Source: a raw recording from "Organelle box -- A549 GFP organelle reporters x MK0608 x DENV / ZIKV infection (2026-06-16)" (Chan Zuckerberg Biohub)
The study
Live human A549 lung adenocarcinoma cells, each well carrying one GFP organelle marker and one mCherry virus reporter, are filmed with or without dengue or Zika virus, and with MK-0608 (an inhibitor of viral genome replication) or its solvent DMSO.

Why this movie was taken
It is one field of well B2, the uninfected control given 30 µM MK-0608; other wells with this marker are uninfected with DMSO, or dengue-infected with DMSO or drug. Top left: GFP-TOMM20 (mitochondrial outer membrane), a maximum projection that may not span the whole cell depth. Top right: label-free phase, one plane. Bottom left: mCherry pAL40, a dengue infection sensor; from general knowledge, such sensors are anchored in the endoplasmic reticulum and move into the nucleus once cut by the viral protease. Bottom right: merge, GFP green, mCherry magenta. Spinning-disk confocal; 4 frames, at 0, 6, 12 and 18 h after the first; 0.353 µm per pixel. Fluorescence is shown with gamma 0.7 and fixed contrast, and the brightest parts can saturate. There is no correction for bleaching, drift or focus. Cells can move, divide or detach unseen between frames.

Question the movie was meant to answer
Without virus but with the drug, do the mitochondria, the sensor's distribution, and cell number and shape change over 18 h, and if so how?

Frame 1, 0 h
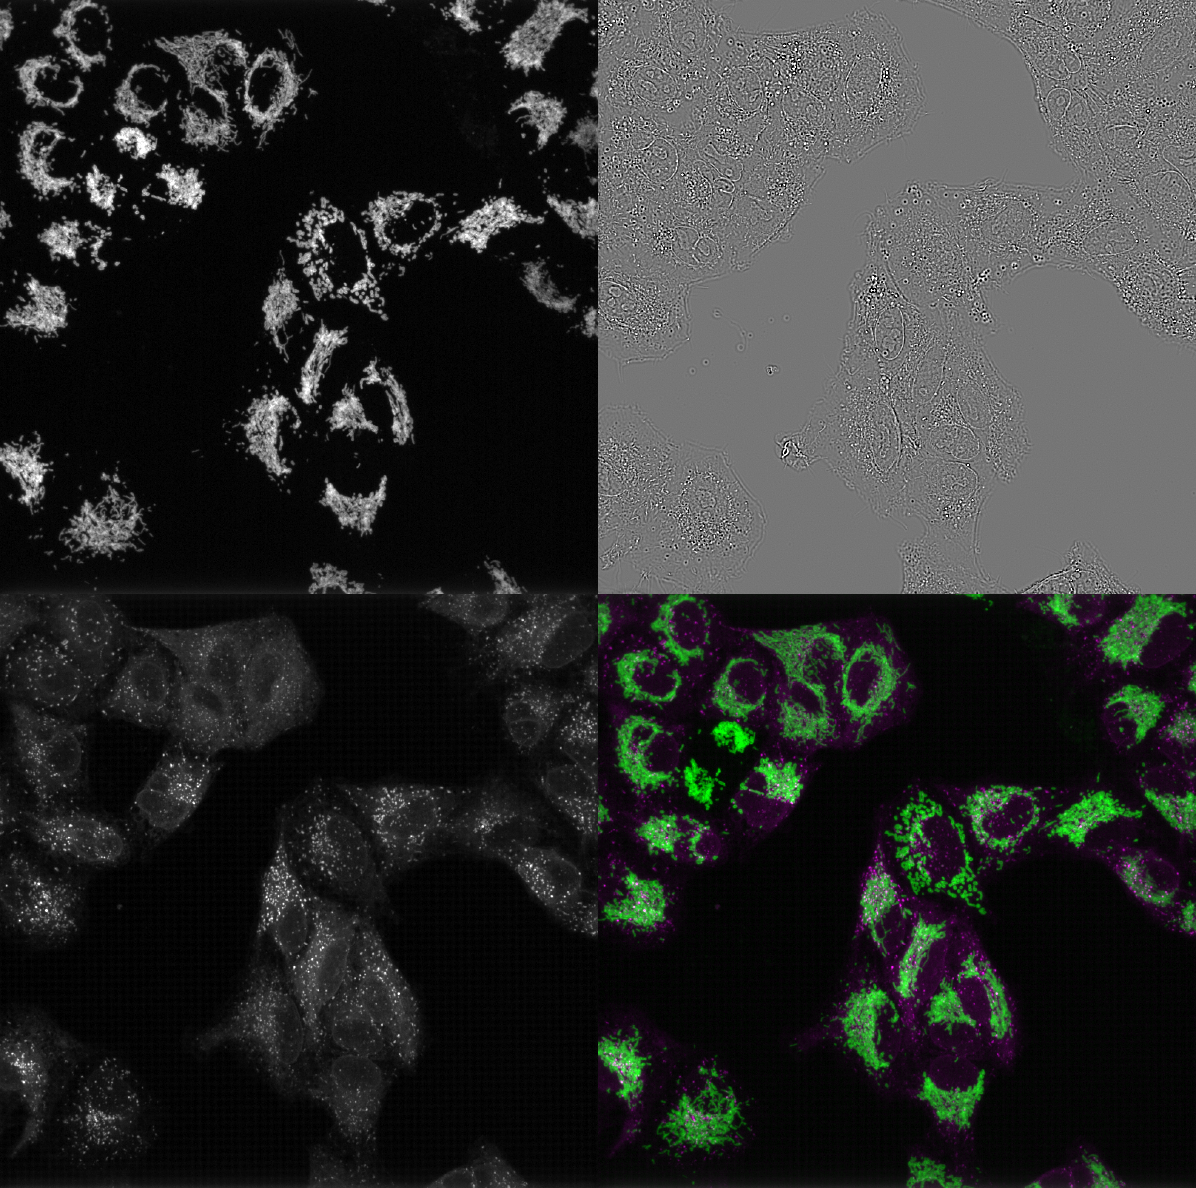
These A549 cells are an uninfected control for drug effects. MK-0608 (7-deaza-2'-C-methyladenosine) is a nucleoside analogue whose triphosphate blocks flavivirus RNA polymerases (PMC4862633), so with no virus present any change should come from the drug or from ordinary growth. Mitochondria are worth watching because related 2'-C-methyl ribonucleotides are poor but chain-terminating substrates of the mitochondrial RNA polymerase in vitro (PMC3499576), which could slowly impair respiration and remodel the network. In healthy cells, fusion and fission balance that network while microtubule motors spread it from around the nucleus.

At this point the cells are flat, adherent and gathered in epithelial islands covering about two thirds of the field, with thin spread margins and open substrate between them. None is clearly in mitosis. GFP-TOMM20 outlines mitochondria packed around nuclei as rings, crescents or one-sided caps. Most are short to medium tubules, some cells extend longer threads, and one large cell in the central island holds separate, thick, rounded mitochondria; alone, that cell could reflect stress or normal variation.

The sensor is diffuse plus puncta. Its diffuse signal over nuclei runs from dimmer than to about equal to the nearby cytoplasm, several nuclei are rimmed as expected of an ER-anchored protein, and none is filled as viral protease would cause. The puncta are probably lysosomal mCherry or aggregates. A few compact cells in the upper-left island have bright mitochondria but almost no sensor, and cells edging the right-hand island are very dim in both markers though plain in phase. Expression is therefore uneven: sensor-poor cells could not report cleavage, and bare-looking fluorescence is not always bare substrate.

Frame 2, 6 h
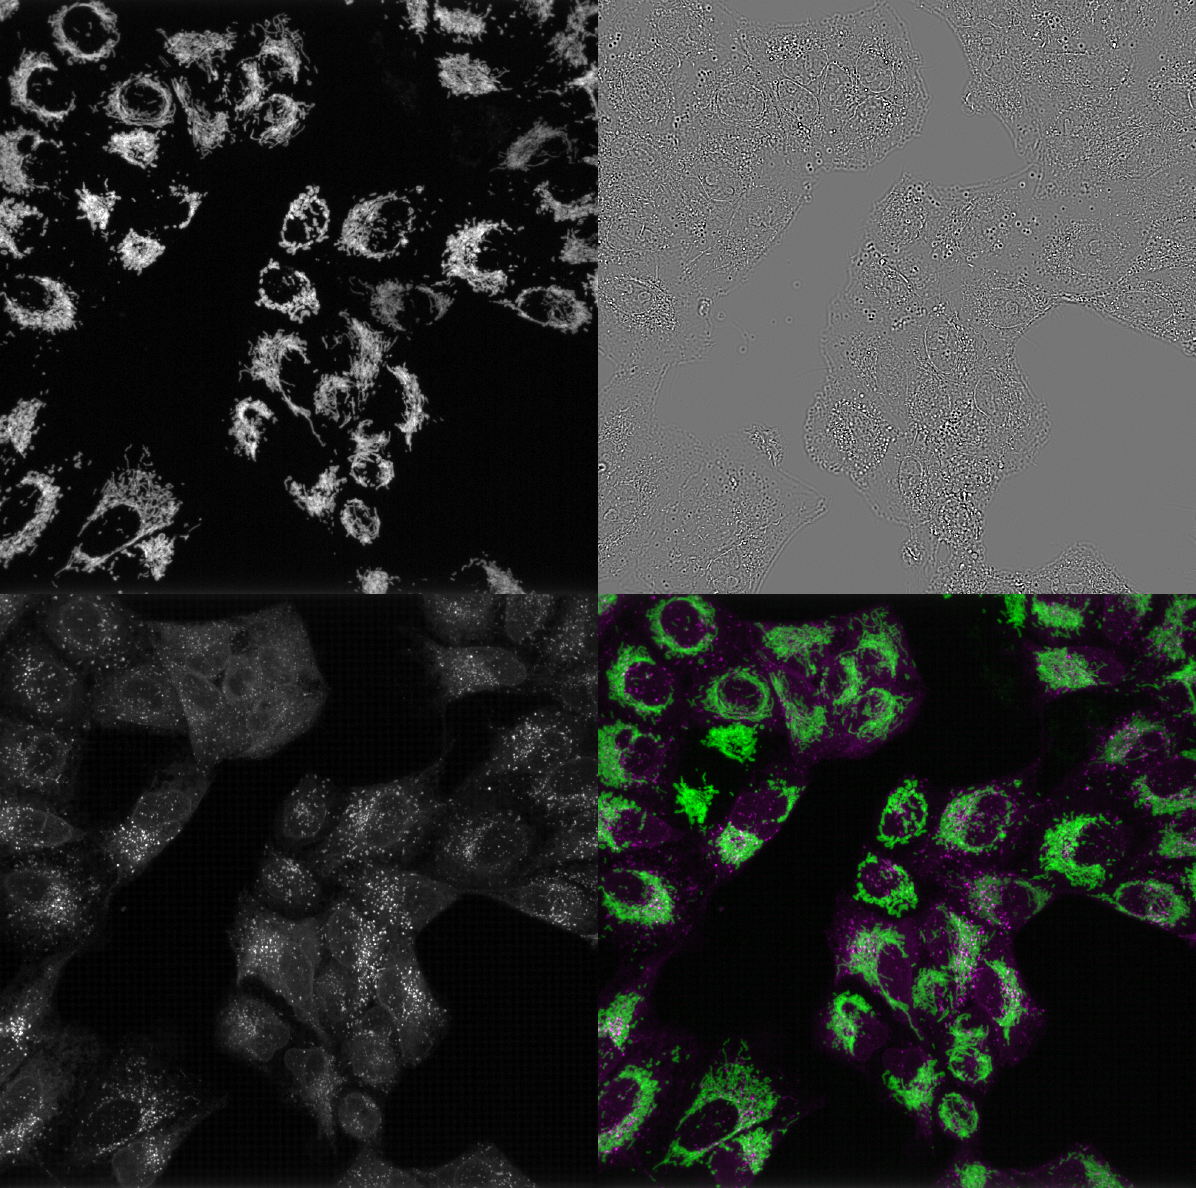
The cells keep growing and rearranging under the drug, and some have probably divided. Where the large cell with thick, separate mitochondria sat, two smaller neighbours now carry similarly thick mitochondria, partly joined into chains around their nuclei. They are most likely its daughters, although mitosis itself fell between frames. That argues against this cell having been arrested or dying, but does not explain its unusual mitochondria: pre-mitotic fission could account for their separation, yet the thickness persists after the presumed division. The sensor-expressing group at the edge of the upper-left island also holds more and smaller nuclei within nearly the same outline, which fits division there too. Small, rounded-up cells with ring-like mitochondria at the lower end of the central island could be other recent daughters, or cells that moved in.

Elsewhere GFP-TOMM20 still shows tubules, with long threads in a lower-left cell and one central cell, so there is no general fragmentation that would suggest mitochondrial toxicity. The islands have spread, as motile epithelial cells do, raising cover from about 64% to 76%. Cells almost dark in both markers lead the right-hand island into the upper channel, so phase shows this advance better than fluorescence. Sensor puncta per covered area are unchanged overall, so their local prominence in the central island is cell-to-cell variation and gives no sign of general accumulation. Diffuse sensor over nuclei is still about level with the cytoplasm, and no nucleus fills with it.

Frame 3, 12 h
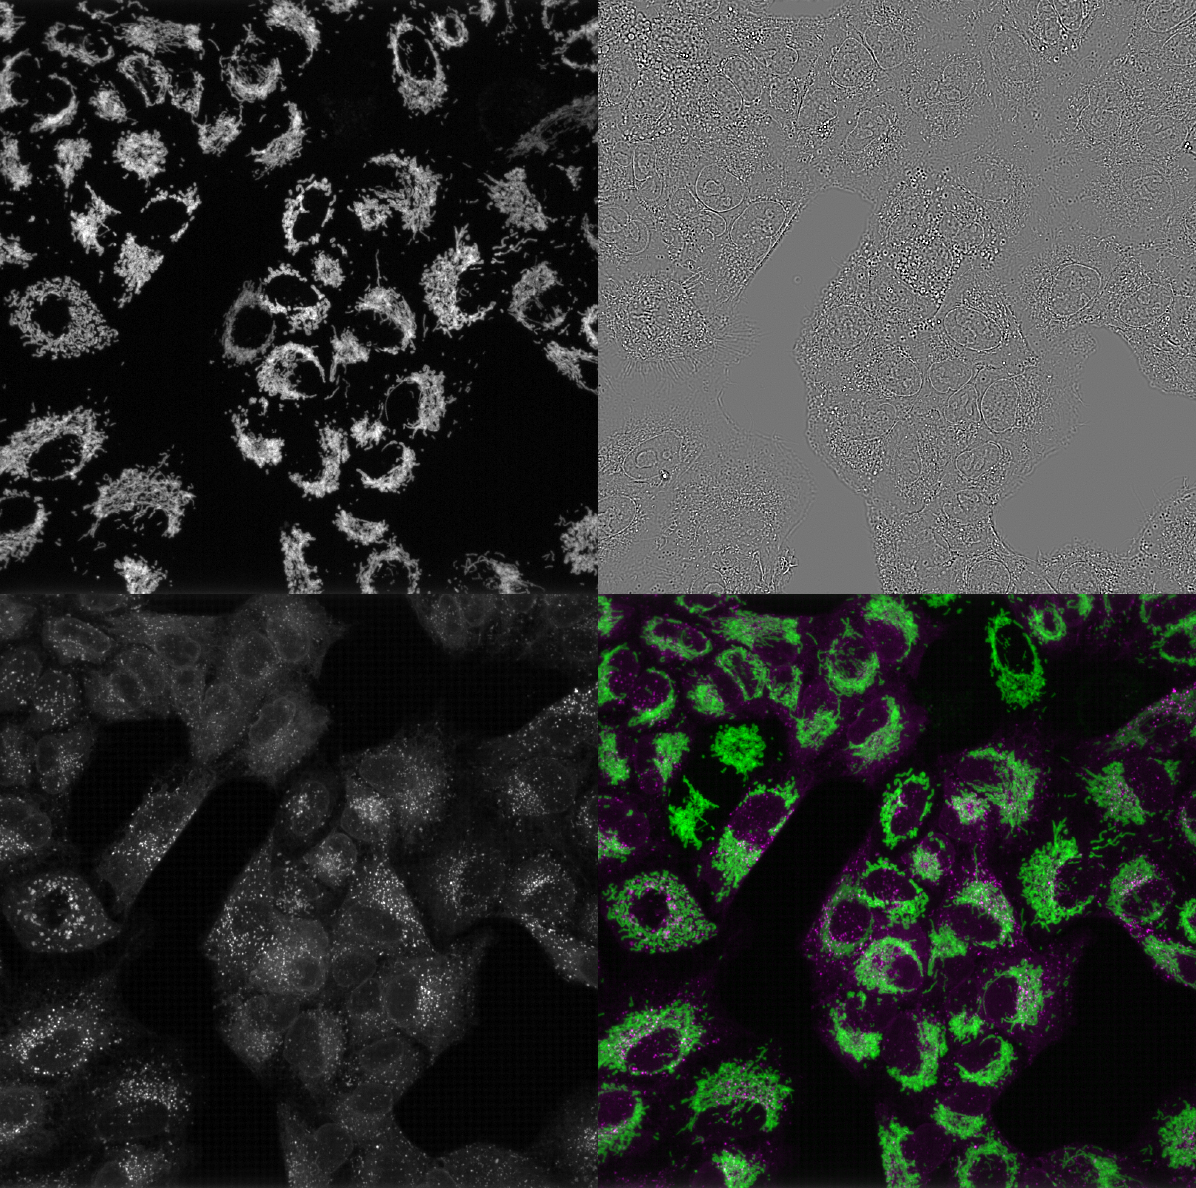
The cells continue to divide and close the open substrate under the drug. One cell on the left is almost certainly in mitosis: its margin has pulled in, leaving a fringe of retraction fibres, and the nuclear outline and nucleoli seen at that place at 6 h have gone. Its mitochondria are many short, separate pieces around a centre from which sensor is unusually strongly excluded, as condensed chromosomes would exclude it. Retraction fibres mark the loss of adhesions at mitotic entry (PMC9106588), so the short mitochondria most likely reflect mitotic fission and do not suggest injury. Its coarse sensor puncta may be clustered lysosomes.

The upper channel between islands, partly bare at 6 h, now shows cell texture in phase. It holds a cell with ring-shaped mitochondria and almost no sensor, and neighbours dim in both markers, so the gap that remains in the sensor channel is misleading. The upper-left island contains more, smaller cells, probably from unseen divisions plus migration. The compact cells at the lower end of the central island have apparently flattened, as daughters re-spreading after mitosis would.

The two presumed daughters keep coarse, beaded mitochondria, so this may be a lasting trait of that lineage. The long-threaded lower-left cell has gathered its network into a broad cap, while most neighbours keep tubules. Interphase nuclei carry diffuse sensor at about the cytoplasmic level or below, and none accumulates it, so there is no sign of cleavage.

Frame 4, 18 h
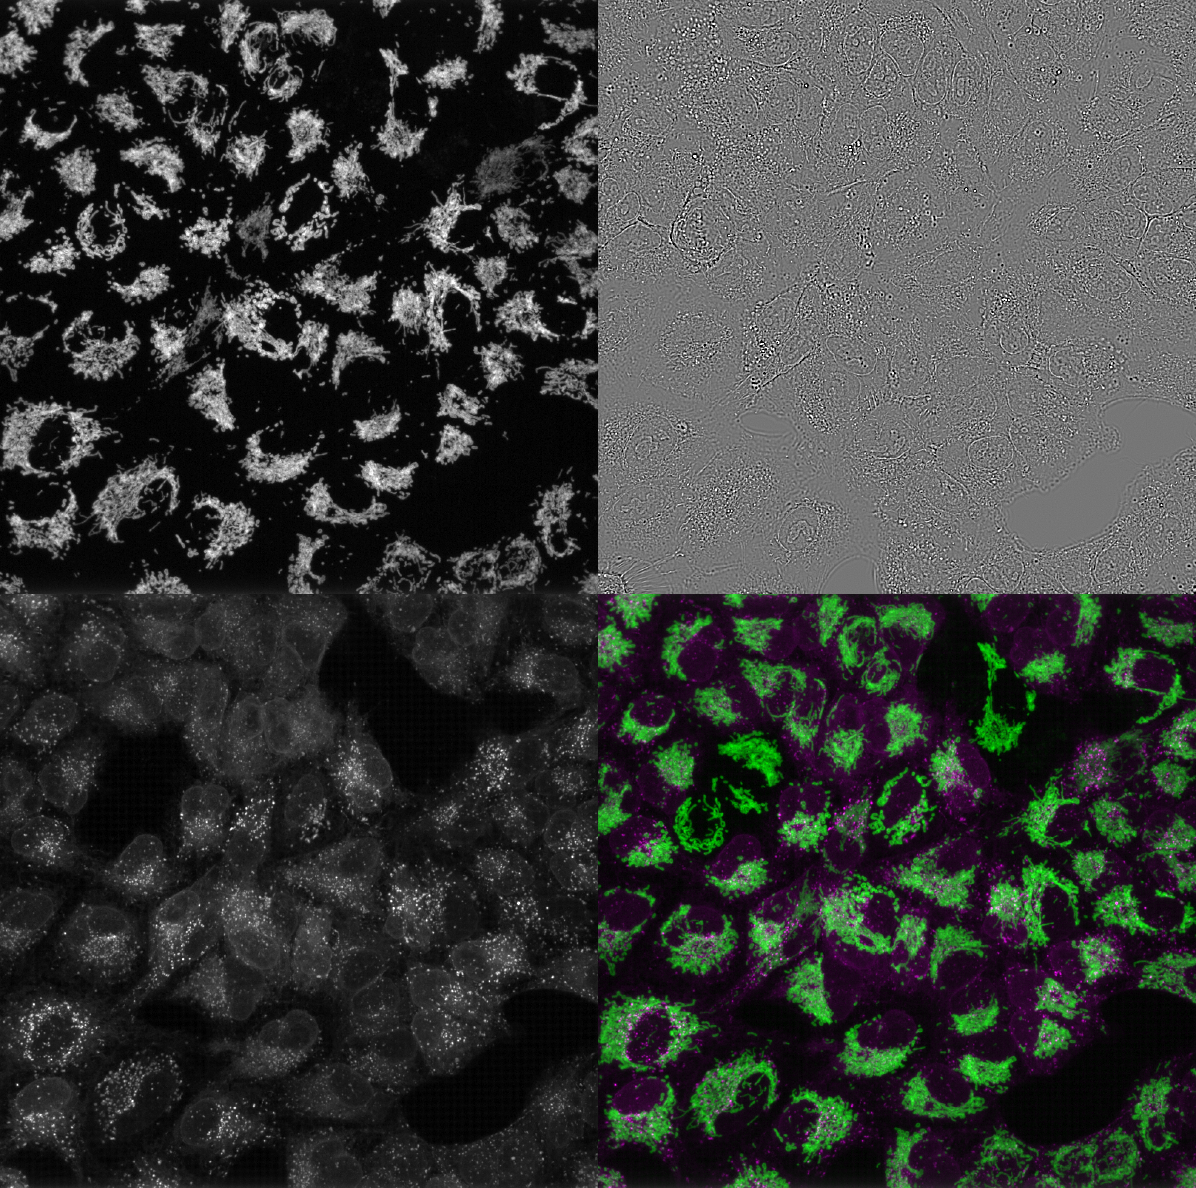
The cells have kept proliferating and migrating under the drug and are now nearly confluent. Phase shows cell texture across most of the former channel between the left and central islands, with the main bare patch at lower right; the larger sensor gaps above are filled by sensor-poor cells. GFP-TOMM20 marks more and more closely spaced perinuclear clusters, many of them compact caps, probably because crowding narrows each cell's footprint and draws mitochondria in.

A sensor-poor cell on the left is probably in mitosis. In phase it has rounded within a thick, folded contour and holds a central bar of contrast resembling a metaphase plate, while its thick, looped mitochondria form a ring around that centre. Its unusual mitochondria therefore need no drug effect to explain them. The cell seen dividing at 12 h is no longer rounded there; two adjacent interphase cells with sensor-rimmed nuclei now lie at or near its site and could be its daughters.

Most cells keep tubules, and the long-threaded lower-left cell still has its network, now curved around the nucleus. Thick, beaded mitochondria persist in two central cells, with similar coarse forms in a few neighbours. Inheritance, crowding or a slow drug effect in some cells remain possible, but coarse forms also occur in uninfected vehicle-treated cells.

The sensor remains diffuse and punctate. Nuclear signal ranges around the cytoplasmic level, as it has since the start, and none shows the strong filling expected after cleavage. There is no sign of general toxicity or cell loss.

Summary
A549 cells are epithelial carcinoma cells that divide, crawl and spread until they meet neighbours. Their mitochondria are shaped by fusion and fission and positioned around the nucleus along microtubules. These uninfected cells kept growing under MK-0608. At 0 h they formed islands separated by bare substrate. By 6 h the large cell with thick, separate mitochondria had apparently been replaced by two similar, smaller cells, and by 12 h the upper channel was occupied, partly by cells almost dark in both markers. At 18 h the layer was nearly confluent: cover rose from about 64% to 97%, and resolved perinuclear mitochondrial clusters roughly doubled, from 26 to 51 (merged clusters are undercounted). Division and immigration probably both contributed. Two cells were probably caught in mitosis: one on the left at 12 h, with retraction fibres and no visible nucleus, and a rounded sensor-poor cell at 18 h.

GFP-TOMM20 kept marking tubular networks in most cells, with more compact caps as the cells crowded. Coarse, beaded mitochondria stayed in a minority. The dengue sensor stayed diffuse and punctate, as expected without viral protease. There was no obvious wave of death or detachment.

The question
Largely answered for visible change, not for drug cause. Cell number and coverage clearly rise, and footprints generally shrink with crowding (0 versus 18 h). Mitochondria become more compact around nuclei without general fragmentation; coarse forms are present from 0 h, and one conspicuous example at 18 h is probably mitotic. Diffuse sensor over nuclei stays around the level of nearby cytoplasm in all four frames, without a trend, whereas nuclei in dengue-infected, vehicle-treated cells were about five times brighter than their surroundings by 12 h. Sensor puncta per covered area show no steady rise.

Two uninfected DMSO fields also approached confluence (cover 0.76 to 0.98 and 0.66 to 0.94; clusters 31 to 46 in both), retained mostly tubular mitochondria and contained coarse forms. Thus no drug-specific change is evident, but a few fields from single wells cannot exclude a small one. Shape alone cannot exclude reduced respiration, and six-hour gaps hide most divisions, brief rounding and detachment.

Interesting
First, coarse, beaded mitochondria persist from 0 to 18 h at the site of one large cell and its two presumed daughters. They could be inherited, stress-related or a slow drug response, but similar forms under DMSO weaken a drug-specific explanation. I am confident of the shape, not the cause. Track cells every 10 minutes in drug and DMSO, and measure membrane potential and mitochondrial transcripts.

Second, sensor-poor cells occupy the same part of the upper-left island throughout, beside expressing cells, and another group in the upper channel is also very dim for GFP-TOMM20. This suggests heritable silencing or loss of reporters (moderately sure). Sort and regrow the populations, then compare transgene copies and transcripts. Such cells would be missed in infected wells.

Third, coarse sensor puncta surround the centre of the probable mitotic left cell at 12 h. A separate, large lower-left cell has a similar perinuclear collection at both 12 and 18 h, in interphase, so mitosis cannot be the only reason. Lysosomal mCherry accumulation is plausible, since red fluorescent proteins resist lysosomal degradation (PMC9385206) (low to moderate confidence). Test with a lysosomal marker and a protease inhibitor.

